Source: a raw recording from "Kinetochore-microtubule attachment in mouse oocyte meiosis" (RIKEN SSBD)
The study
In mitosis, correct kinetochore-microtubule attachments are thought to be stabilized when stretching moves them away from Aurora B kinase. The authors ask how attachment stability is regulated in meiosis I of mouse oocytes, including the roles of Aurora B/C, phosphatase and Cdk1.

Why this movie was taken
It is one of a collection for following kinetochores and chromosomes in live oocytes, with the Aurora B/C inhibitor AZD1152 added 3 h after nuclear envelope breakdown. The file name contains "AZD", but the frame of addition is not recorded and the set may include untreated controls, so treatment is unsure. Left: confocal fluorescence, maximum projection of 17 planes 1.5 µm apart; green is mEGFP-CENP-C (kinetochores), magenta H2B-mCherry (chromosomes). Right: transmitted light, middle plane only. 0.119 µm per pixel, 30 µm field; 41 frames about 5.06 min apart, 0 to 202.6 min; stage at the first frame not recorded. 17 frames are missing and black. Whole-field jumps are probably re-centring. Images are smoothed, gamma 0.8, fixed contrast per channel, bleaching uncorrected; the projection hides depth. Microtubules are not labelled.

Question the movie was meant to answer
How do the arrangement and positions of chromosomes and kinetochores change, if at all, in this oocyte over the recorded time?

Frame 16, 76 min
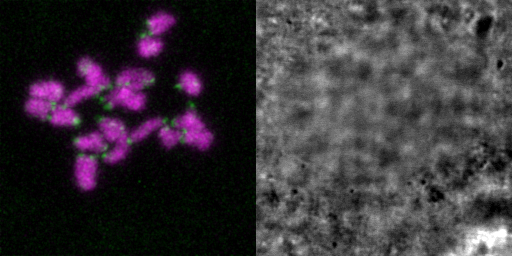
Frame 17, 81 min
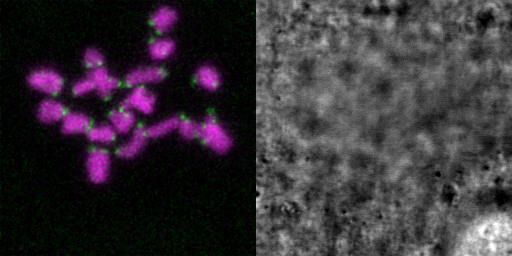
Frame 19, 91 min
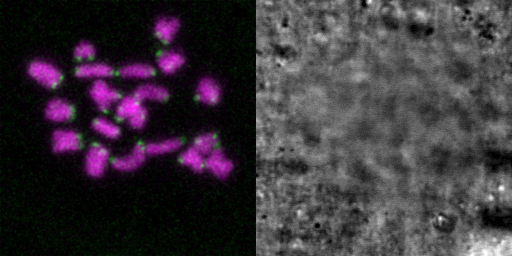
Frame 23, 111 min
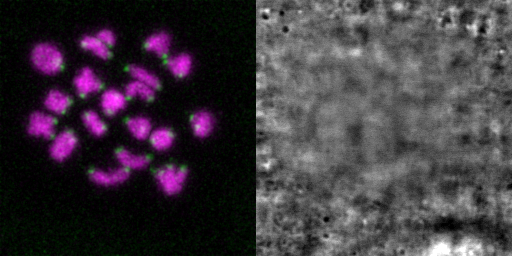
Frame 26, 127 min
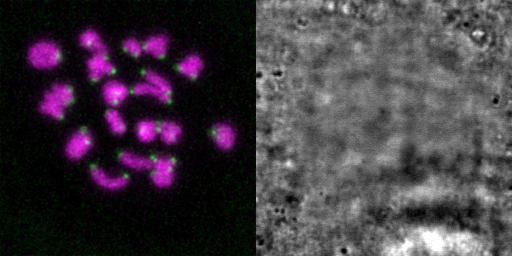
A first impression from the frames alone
Bivalents meet end to end at CENP-C-rich contacts, and one such pair stays together for about an hour. Seen: at 81 and 91 min the slender and curved bivalents touch at a CENP-C-positive end. At 91 min a second pair of rods is also joined tip to tip with crowded CENP-C between them. The slender and curved pair then remain close neighbours through about 137 min, if correctly followed across missing frames, although other bivalents change partners. Known: mouse chromosomes are telocentric, and non-homologous centromeres cluster in prophase oocytes, as the dozen foci at 0 min suggest. Inference: some heterologous centromeres may stay connected, for example by pericentromeric satellite DNA threads, after the cluster appears resolved. Such links would hold neighbours together and could interfere with independent bi-orientation. Shared attachment to one microtubule bundle or chance overlap in depth are the alternatives.

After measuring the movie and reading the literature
Chromosome ends appear to touch, then part
In one mouse egg cell starting its first division, two pairs of chromosomes look joined end to end for a short time, but neither joint is still there at the next usable image, and a flattened image alone cannot show that the ends were ever linked.

What is missing first: whether touching ends are physically linked needs depth, a DNA or satellite stain, and microtubule removal. None is available, so any cause given here is inference.

After the nuclear envelope breaks down, the bivalents of this oocyte individualise and spread. The first reader saw elongated bivalents meeting at kinetochore-bearing ends and suggested that non-homologous centromeres might stay tied together, one pair for about an hour.

In projection both named contacts exist (2 of 2), but neither remains an end contact at the next usable frame (0 of 2). In the curved and slender pair the facing kinetochores are unresolved at 76 min, about 1.2 µm apart at 81 min and 0.8 µm at 91 min, then 2.5, 2.7 and 2.1 µm at 111, 127 and 137 min. The two rods are tip to tip only at 91 min. The first reader was right that the curved and slender bivalents stay neighbours: their centres remain 3.1-3.9 µm apart, if followed correctly. That is ordinary spacing here, where the median nearest neighbour is 3.5 µm away. Green signal at the contacts is at most 1.8 times that around a single focus, as two kinetochores would give.

I tested whether ends point at neighbours more than expected by rotating chromosomes in place with limited overlap. In this oocyte 27 kinetochores lay close to another chromosome against 26.4 expected. The test picks up the curved and slender contact but misses the rods, and detects one added contact pair per frame in 80% of trials. Two companion oocytes gave fewer contacts than expected (33 against 46.9; 7 against 13.4), which shows that the random model is imperfect, and sensitivity there was only 53-63%. A few frames lean towards excess (frame 26, 5 against 2.4; frame 16, 7 against 3.6 in an earlier test). A single real tether would escape.

Lasting neighbourhood varies: 9 of 18 close pairs were still close after 45 min in one companion, 0 of 8 in the other.

The best account is brief closeness of neighbours in a crowded, projected field. Maximum projection over about 24 µm could by itself produce the appearance. A shared microtubule bundle remains possible, since microtubules are randomly oriented around kinetochores at this stage but unlabelled here. A DNA tether has no positive support and is not excluded.

The source abstract does not mention such contacts; the paper itself was not retrieved. The nearest opened work, DNA threads in Drosophila oocytes, is not shown by these pixels. Nothing new is established.

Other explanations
1. Ends drawn together by a shared microtubule bundle or organising centre before bipolarity: about 14% as main cause. For: end-to-end rods at 91 min, parallel rods by 111-137 min; many acentriolar organising centres and randomly oriented microtubules are known at this stage. Against: no contact excess. Untested: microtubules are not labelled.

2. Satellite-DNA or other tether left from clustered prophase centromeres: about 5%. For: clustered bright foci at the first frames; possible excess at frame 16; the pair stays neighbours. Against: ends part by more than 2 µm and no thread is distinguished. Not excluded.

3. Pure depth overlap with no contact: part of the preferred account. The projection alone can produce it, and it cannot be separated from real contact.

4. AZD1152: unlikely, since by the record it was added 3 h after breakdown and these frames are about 1 h after the nucleolus vanishes (inferred), but the addition frame is not recorded and no declared control exists.

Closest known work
Nearest opened: PMC2615114 (passages): DNA threads between homologs, and possible X-4 heterologous threads, in Drosophila prometaphase I oocytes. Same idea of a tether; differs in species, in threads being seen, and mostly in linking homologs.

PMC8699862 (passages): non-homologous pericentromeric and end-to-end associations in mouse spermatocyte prophase. Same species; fixed male prophase, not live prometaphase.

PMC12214816 (passages) and PMC7253481 (passages): mouse oocyte kinetochores and spindle before bipolarity; same cell and stage; these contacts are not reported in the passages read.

PMC6063951 (passages): live mouse oocyte bivalents with a major-satellite label; no inter-bivalent link in the passages read. PMC7478982 (opened): no match for such associations.

Abstract only: PMC4207608, Top2 and heterochromatin separation in Drosophila oocytes; PMC5832872, lateral attachment in mitotic cells.

Left as new: nothing established.

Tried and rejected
Two kinetochore-pair null tests were dropped as main evidence: they missed both named contacts at frame 19 because the foci were unresolved or assigned to one segment, allowed impossible overlaps, and were calibrated only with three planted contacts per frame. They gave 9 against 16.3, 17 against 33.2 and 5 against 6.7. Replaced by the focus-to-neighbour test in a check, which finds one of the two named contacts. Neighbour persistence in the main movie is too sparse (2-3 pairs at frames 23-28). Shorter-lag persistence: after 25 min 23 of 39 (L1) and 6 of 22 (L9), conditional on surviving segmentation. High-gain H2B cannot prove absence of a thread.

